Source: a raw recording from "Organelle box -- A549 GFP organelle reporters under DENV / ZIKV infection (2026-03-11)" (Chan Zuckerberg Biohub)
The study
Live A549 human lung adenocarcinoma cells, each well carrying one GFP-tagged organelle marker, were imaged in 3D every 6 h on a spinning-disk confocal. Conditions were two uninfected replicate wells, Dengue virus and Zika virus. With this marker the archive filmed 17 uninfected fields (wells A2, B2), 9 Dengue (C2) and 9 Zika (D2).

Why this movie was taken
It is one uninfected control field, from well B2, for comparison with the infected wells; it was not chosen for what it shows. Left panel: GFP-tagged LAMP1 (lysosome marker), in grey, maximum projection that may not span the cells' whole depth, reduced in size, gamma 0.7, fixed contrast; the brightest parts can saturate. Right panel: label-free phase of the same field, one plane, reconstructed from brightfield. Scale 0.353 µm per pixel. Only 4 frames, at 0, 6, 12 and 18 h after the first frame; filming began a few hours after virus was added to the infected wells. Cells can move, divide or detach unseen between frames. No correction for bleaching, drift or focus. No channel reports infection, and fields of one well may overlap.

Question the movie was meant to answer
Without virus, how do the LAMP1 signal, its distribution within cells, and the cells' shape, number and position compare across the four time points?

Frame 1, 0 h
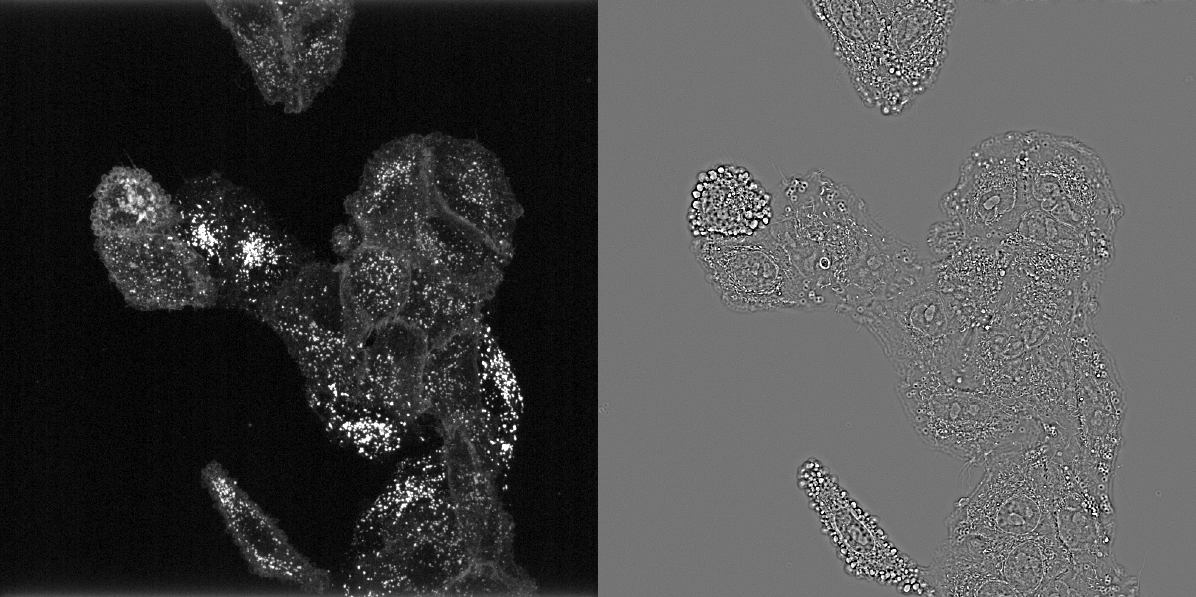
These A549 lung epithelial cells carry GFP-tagged LAMP1, a membrane glycoprotein that lines late endosomes and lysosomes, the compartments that degrade endocytosed and autophagic cargo. In other cells, LAMP1 reaches lysosomes directly from the Golgi or by way of the plasma membrane, while dynein draws lysosomes toward the nucleus and kinesins carry them outward. Dengue and Zika viruses enter through acidifying endosomes, so this uninfected field shows how much the compartment varies without virus over 18 h.

Most cells are spread and adherent, joined into an irregular island with free edges, and their nuclei with nucleoli are visible in phase. Their lysosomes are discrete puncta, scattered through many cells but densely clustered in a few, including two neighbouring groups near the island's left arm, which could belong to one cell or two. Total signal also differs sharply between neighbours, probably through unequal reporter expression as well as lysosome content. Fainter LAMP1 along cell borders fits a plasma-membrane pool, though overlapping membranes in the projection would strengthen it.

Not every cell is quiescent: a rounded cell at the tip of that arm is covered in bleb-like protrusions, and a narrow spindle-shaped cell below has a similarly beaded margin. Stress, early death or, for the round cell, division could explain this; one frame cannot decide.

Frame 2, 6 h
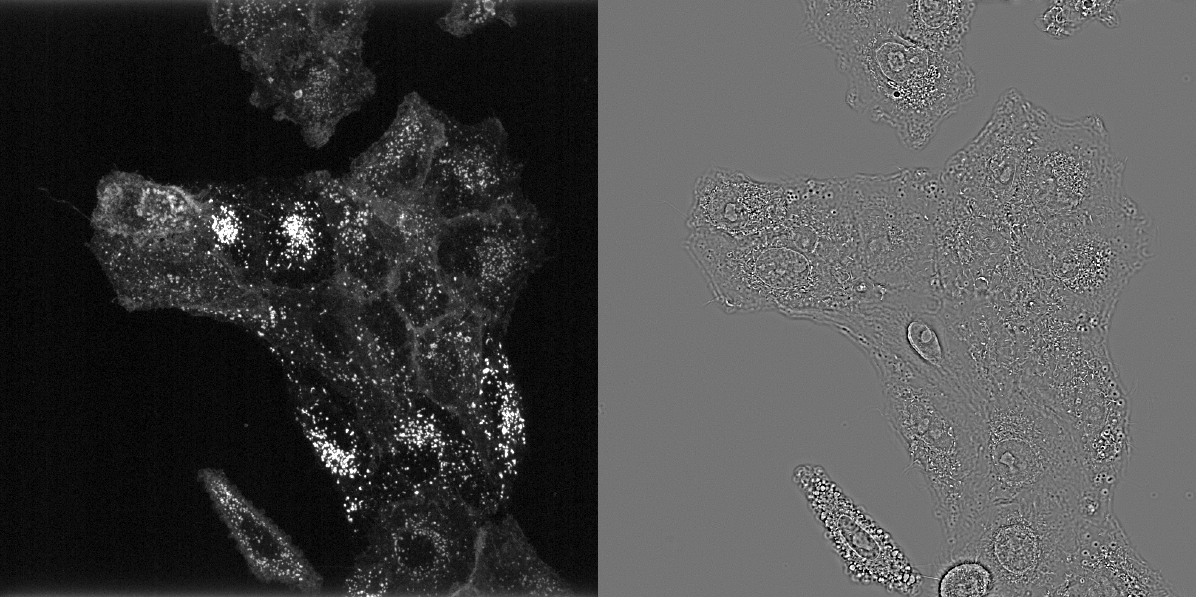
The island has spread and rearranged: its cells extend broad, angular margins, and the left arm now joins the upper lobe as a continuous sheet. The blebbing cell at the arm's tip appears to have flattened, keeping its bright, reticular LAMP1 and trailing a thin fibre, which argues against early death. It may have been respreading after division or attachment, though the switch itself was missed. The spindle-shaped cell has barely moved and remains beaded.

The two lysosome groups in the arm have moved apart, from about 19 to 25 µm between centres, and nuclei nearby in phase make two cells more likely. Neither has clearly gathered: the left one keeps a dense core of about the same size, while the right one has spread slightly. Each lies close to a nucleus, so the growing distance is probably the cells themselves spreading and separating, rather than a change in dynein or kinesin transport. Lower in the island, other lysosome-rich cells have shifted and elongated, and neighbours still differ strongly in LAMP1. Total signal is almost unchanged although the cells cover about a fifth more area, which fits the same lysosomes being laid out in flatter cells.

A smooth, rounded cell has appeared at the lower edge, possibly entering mitosis; its chromosomes are not resolved. Dense lysosome groups and cell rounding therefore occur here without virus.

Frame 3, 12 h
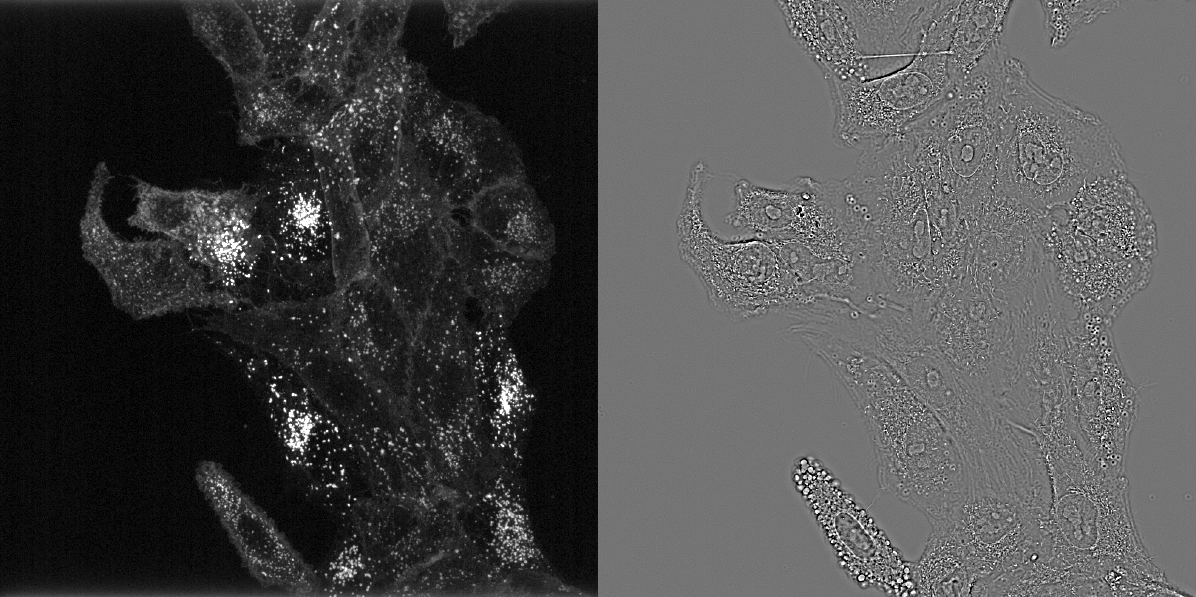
The epithelial cells are remodelling their contacts: the separate group above has met the island and now forms one sheet with it, while two cells at the arm's tip have pulled apart along their outer edges, leaving a curved gap. Fine LAMP1-positive threads nearby fit retraction fibres left by moving membrane. Migration and contractile tension probably drive both changes, and long striations in phase through the lower sheet may be stress fibres.

Lysosomes follow no common direction. The arm's right-hand cluster stays compact, whereas the left one is looser and overlaps the reticular cell, so some puncta may belong to either cell; a nucleus lies just outside that cell, under the cluster. In the lysosome-rich cell on the lower left margin, the edge-hugging band has become a rounder cluster a few micrometres farther from the free edge. Its puncta are no closer together than at 6 h, so this looks like a change of shape and place beside the nucleus more than stronger gathering. The lysosome-rich cell that lay inside the lower sheet is no longer evident there, and a similar one now lies near the lower right edge; one cell may have travelled about 30 µm, or two cells may have changed.

The rounded cell at the lower edge is gone; it may have divided, respread or left. The spindle-shaped cell stays put and beaded, its beads about as large as at 0 h, so whatever causes them has neither progressed nor resolved.

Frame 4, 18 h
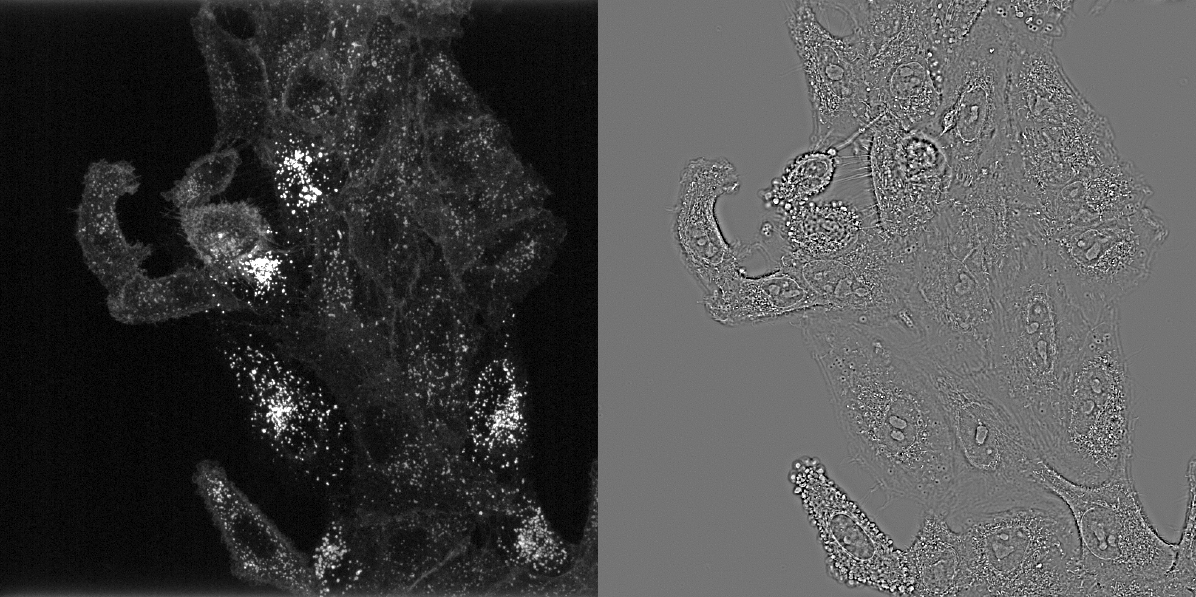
The cells keep remodelling without virus, and some round up again. At the arm's tip, the reticular LAMP1 cell has contracted into a compact body fringed with fine fibres, and its surface is beaded once more, as the round cell there was at 0 h; a smaller oval cell beside it is beaded too. Straight fibres, probably retraction fibres, run from these cells to the edge of the sheet, as expected where cells have pulled away from each other. In HeLa cells, loss of adhesion in interphase and entry into mitosis both cause rounding that leaves such fibres [PMC10165398], so rounding alone does not identify the cause. The crescent-shaped region beyond them now contains two nuclei where one was evident at 12 h. Unseen divisions could explain both pairs, but migration or contraction is possible.

Contraction also clarifies ownership: the arm's left lysosome cluster has tightened outside the reticular cell, over a separate nucleus, so most of its puncta probably belong to a neighbour. The right cluster, in contrast, has spread into two lobes of larger bright clumps beside a dense, rounded body in phase, in a cell whose edge is drawn taut. Lysosome fusion, crowding or stress could contribute.

The lower left cell keeps a cluster beside its nucleus, only slightly looser than at 12 h and now farther from the free edge. The beaded spindle cell remains attached, arguing against rapid death. Total LAMP1 is within about 10% of its 0 h level although cells now cover roughly half as much area again, so the average per covered area is about a quarter lower; spreading, growth or bleaching could explain this.

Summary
In these uninfected A549 cells, GFP-tagged LAMP1 marks the late endosomes and lysosomes, with a fainter pool at cell borders that is probably plasma membrane. In other cells, opposing dynein and kinesin transport sets lysosome position, and here it varied from cell to cell while the epithelium remodelled. At 0 h, an irregular island and a separate group above it held mostly scattered puncta and a few lysosome-rich cells. By 6 h the island had spread, the blebbing cell at the arm's tip had apparently flattened, and the arm's two lysosome groups had moved apart without clearly tightening. By 12 h the two groups of cells had met, a gap had opened at the arm's tip, and the lower left cell's band of lysosomes had become a rounder cluster farther from the edge. By 18 h that cluster persisted, slightly looser; the arm's left cluster was compact and its right one spread into larger clumps; and cells at the arm's tip had contracted, two of them rounded and beaded. Migration and contractility probably drove the shape changes. The beaded spindle cell stayed attached throughout.

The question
The movie answers this partly. Total LAMP1 signal stays within about 10% of its 0 h level while the cell-covered area rises about 1.5-fold, from roughly 41 to 61% of the field, so the average per covered area falls by about a quarter. Three other uninfected fields also show a rise in covered area and a fall in average signal per covered area, so this is not special to this field; spreading, growth and bleaching cannot be separated, and saturation and the projection limit the measurement. Distribution changes cell by cell: the arm's left cluster loosens by 12 h and tightens by 18 h, its right one ends looser, and the lower left cell's cluster changes shape and place more than tightness. Shape and position change clearly, through spreading at 6 h, joining at 12 h and contraction at 18 h. Cells also enter across the field's edges, so proliferation is unproven. One field cannot define the normal range.

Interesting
1. Lysosome grouping may be reversible in the arm's left cluster, which loosens at 12 h and is compact again at 18 h. It could reflect changing motor balance, nutrient state or cell shape; the cell overlaps a neighbour at 12 h, which could exaggerate the loosening. I am only moderately confident, since identity across 6 h gaps is inferred. Imaging every few minutes, with dynein inhibition or nutrient shifts, would test it.

2. Lysosome-rich cells show bright puncta but little surface LAMP1, clearest in the arm at 6 h, whereas the reticular cell and its neighbours show more diffuse signal. Similar cells appear in an uninfected field of the other well. Cells may differ in LAMP1 sorting, lysosome content or reporter expression. The contrast is clear; its cause is uncertain. Surface anti-LAMP1 staining, total LAMP1 immunostaining and an acidity dye would separate these.

3. Beading looks reversible and recurrent at the arm's tip: the round cell apparently flattened by 6 h, was still flat at 12 h, and was rounded and beaded again at 18 h beside a beaded oval cell, while the spindle cell stayed beaded for 18 h. LAMP1 outlines the beads of the round cell at 0 h, which fits blebs of plasma membrane, though vacuoles are not excluded. Contractility, loss of adhesion, division or stress could each cause it, and beaded cells also occur in other uninfected fields. The change is clear; cell identity across the gaps and the cause are not. Membrane and actin labels, viability dyes and a myosin inhibitor would help.

